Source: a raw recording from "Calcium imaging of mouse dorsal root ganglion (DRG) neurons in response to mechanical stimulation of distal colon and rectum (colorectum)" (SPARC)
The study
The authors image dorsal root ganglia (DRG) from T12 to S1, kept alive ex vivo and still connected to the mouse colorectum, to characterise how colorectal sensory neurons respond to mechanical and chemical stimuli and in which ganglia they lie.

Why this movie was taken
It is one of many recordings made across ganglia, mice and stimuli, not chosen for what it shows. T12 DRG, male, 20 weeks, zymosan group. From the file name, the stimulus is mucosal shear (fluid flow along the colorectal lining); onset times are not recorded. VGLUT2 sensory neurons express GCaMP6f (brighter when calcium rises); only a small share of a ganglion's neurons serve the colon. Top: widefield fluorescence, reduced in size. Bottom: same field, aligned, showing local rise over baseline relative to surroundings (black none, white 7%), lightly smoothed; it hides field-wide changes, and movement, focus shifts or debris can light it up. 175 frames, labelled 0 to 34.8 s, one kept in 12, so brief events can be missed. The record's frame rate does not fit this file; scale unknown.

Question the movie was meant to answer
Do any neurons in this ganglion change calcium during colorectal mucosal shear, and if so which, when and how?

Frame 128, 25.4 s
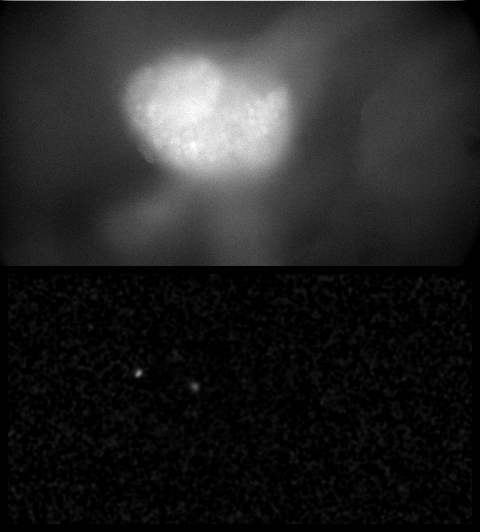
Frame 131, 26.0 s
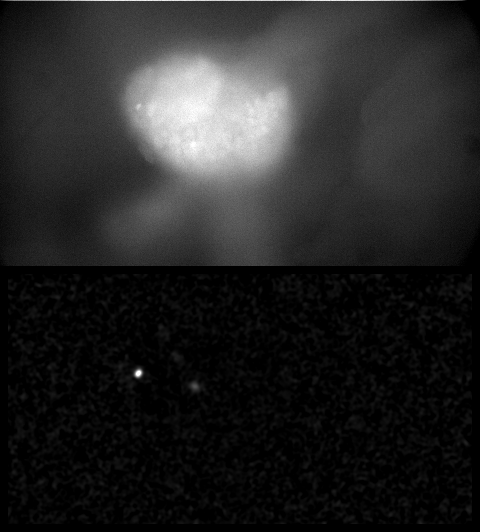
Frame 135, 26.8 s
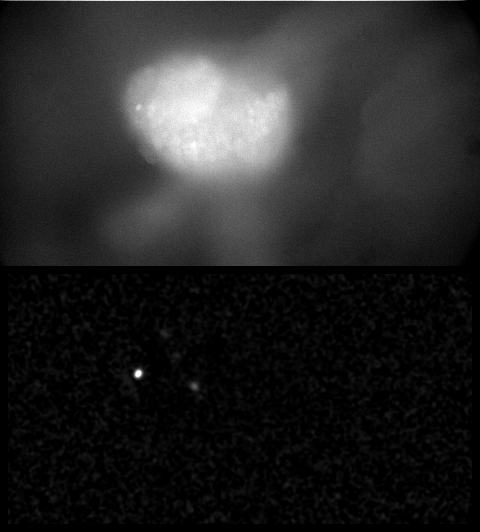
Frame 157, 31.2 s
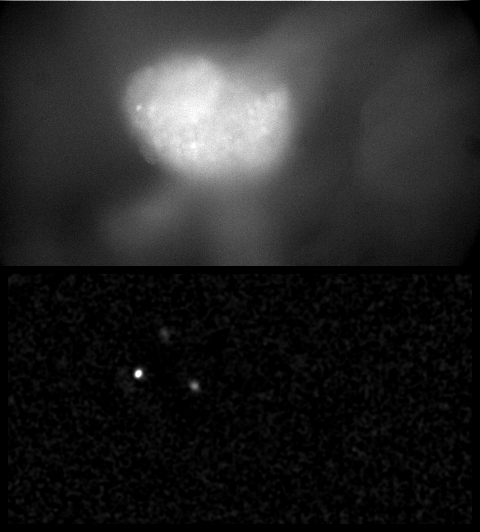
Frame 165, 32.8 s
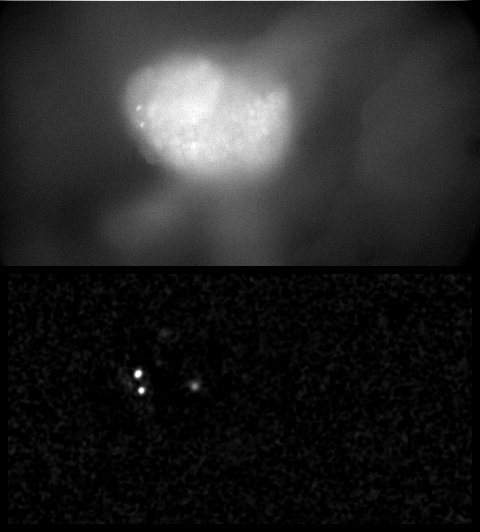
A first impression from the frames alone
Abrupt, then very sustained calcium plateau in a single small neuron. Seen: this soma goes from barely detectable at about 25.0 s to saturating the 7% display by 25.8 s. It stays compact and fixed to 34.8 s. The notes measure about 23% above rest near 28 s and about 20% at the end, so it hardly decays for nearly 10 s. Established: GCaMP6f in a soma normally falls within a second or so once spikes stop, and mucosal afferents typically give brief bursts. Inference: tonic firing is the simplest reading. A plateau held by calcium release from stores, impaired extrusion or damage to a superficial cell at the ganglion edge would look the same. The near-flat top is the unexplained part, because irregular firing should make it fluctuate.

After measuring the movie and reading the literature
One sensory neuron's calcium switches on, stays high
In one of six recordings examined, one small nerve cell in a mouse sensory ganglion brightened within about a second while fluid washed the gut lining and stayed bright for the remaining nine seconds; ordinary repeated firing can explain this, and neither the cause nor a link to the fluid flow was tested.

The deciding tests cannot be run here: full-rate trace, stimulus times, nerve block, a repeat. What follows concerns one cell and one event, in 1 of 6 movies.

The ganglion holds the bodies of sensory neurons, a few of which supply the colon. One small cell at its edge stays at rest for 25 labelled seconds, then brightens in place and remains bright to the end. That is confirmed in the raw images. It reaches about 17% over its surroundings in 0.6 s, pauses, peaks at 22-24% and ends near 20%. The reader's figures are right. Drift, repeated frames, panel clipping and debris do not explain it. The processed bottom panel is not needed to see it.

The reader found the flat top unexplained. It is indeed flat: 0.52% variation against 0.46% at rest. A linear model with the source paper's 1.31 s transient fits only near-regular or very fast firing. That result did not survive a wider test. If the indicator is well into saturation, irregular firing at 4-5 Hz looks as smooth, and so it does with slow clearance, although the fast rise then needs an opening burst. Keeping one frame in 12 hides ripple further. Nor is the cell peculiar: of nine elevated epochs measured in this ganglion, three fluctuate clearly, four including this one are smooth and two lie between; several of these are weak measurements.

Firing remains the leading explanation, at about 63%, by inference. The rise is stepped. A neighbour that lights up 7 s later overshoots and dips, and in the distension movie it is active before the likely stimulus and returns to rest. Calcium held up without spikes, or injury, is not excluded. The cell is silent in the distension movie, but which recording came first is unknown, so recovery is not shown.

A response to shear is not shown. Tissue shifts at about frames 25-30 and 135-140 in both T12 shear movies probably mark flow on and off. The cell would then switch on about 20 s into flow and outlast it. It did not appear in any of five other movies, of which only one shows the same layer, under another stimulus. The animal is in a zymosan group and there is no untreated T12 comparison.

The nearest paper is the source itself, PMC7991386: fast firing sums into raised fluorescence and most cells lose single-spike ripple at 4 Hz. Ongoing activity in inflamed ganglia is also published (PMC11017743). What is left as new is a single well-measured example with late onset and persistence. I score it as a new case of a known kind.

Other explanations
1. Calcium held up without matching spikes (store release, mitochondria, slow extrusion), about 21%. For: near-zero decay; excess-fluctuation CV 0.015; one soma in this ganglion, (99,172), takes 35 frames to fall from 80% to 35% of peak, against 7 for another. Against: stepped rise; saturation makes firing look equally flat.

2. Injury or calcium overload of a cell at the edge, about 12%. For: position; no recovery within the movie; B, also at the edge, rises 7 s later. Against: slight decline rather than a climb; B recovers elsewhere. A is at rest in the distension movie, which counts only if that was recorded later; file number 2 before 3 suggests earlier, frame position weakly suggests later. Not excluded.

3. Movement, focus or debris, about 4%. Against: rise in place, fixed centroid, stable controls, onset about 8 frames before the tissue shift.

4. Shear-evoked mucosal afferent discharge, a sub-case of the leading explanation, about 15% of the total. Against: late onset and persistence past the presumed end of flow.

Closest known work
Nearest: PMC7991386 (opened) - same laboratory, preparation and indicator. Same: fluorescence sums at higher rates and single-spike ripple is mostly lost at 4 Hz. Differs: electrically driven or stimulus-evoked; no late-onset plateau outlasting shear described. Left as new: only one unrepeated example with that timing and steadiness.
- PMC6513768 (opened in part): L5-S1 version. GCaMP6f returns to baseline in 1-2 s; above 4 Hz accumulated fluorescence is a proxy for firing rate; buffering differs between cells. Differs: lumbosacral ganglia, 27 s recordings, no smooth plateau in the passages read.
- PMC11017743 (opened in part): spontaneous GCaMP6s activity in L4 DRG after inflammation, 91.9% blocked by nerve lidocaine; 31.5% of neurons predicted active, 10.2% in controls. Differs: somatic nerve, in vivo, longer traces.
- PMC5106201 (opened, word search only): in vivo DRG GCaMP3; nothing on plateaus found.
- PMC3791392, PMC10894664, PMC4220011, PMC11232372 (not opened; abstract openings only): colonic afferent firing or sensitisation, or calcium-loaded injured neurons in brain slices.

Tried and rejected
- My first claim, that the smoothness excludes ordinary irregular firing: withdrawn. It holds only for a linear, fast indicator; saturation or slow clearance removes it.
- Smoothness as peculiar to A: rejected. Of 9 elevated epochs measured in this ganglion, 3 fluctuate clearly (CV 0.19-0.27), 4 including A have CV of 0.02 or less, and 2 have 0.05-0.06. Two of the smooth ones had noisier quiet periods than plateaus, and B's main-movie window is only 7 frames and leaves out its overshoot, so these are weak.
- Duplicate or spliced frames: none.
- Drift or focus as the cause: onset precedes the shift and controls are flat.
- Clipping making the flat top: panel maximum in the box is 229. The original file cannot be checked.
- Simultaneous second focal plane as an independent check: A is absent from layer 1, and nothing shows the layers were taken together.
- Acquisition order from position and image similarity: inconclusive.
- Counting spikes from the rise: not attempted at one frame in 12.
- The 10% crossing at frame 122 in a check is the weak earlier event, not the main onset.
- The first script failed on a missing module.

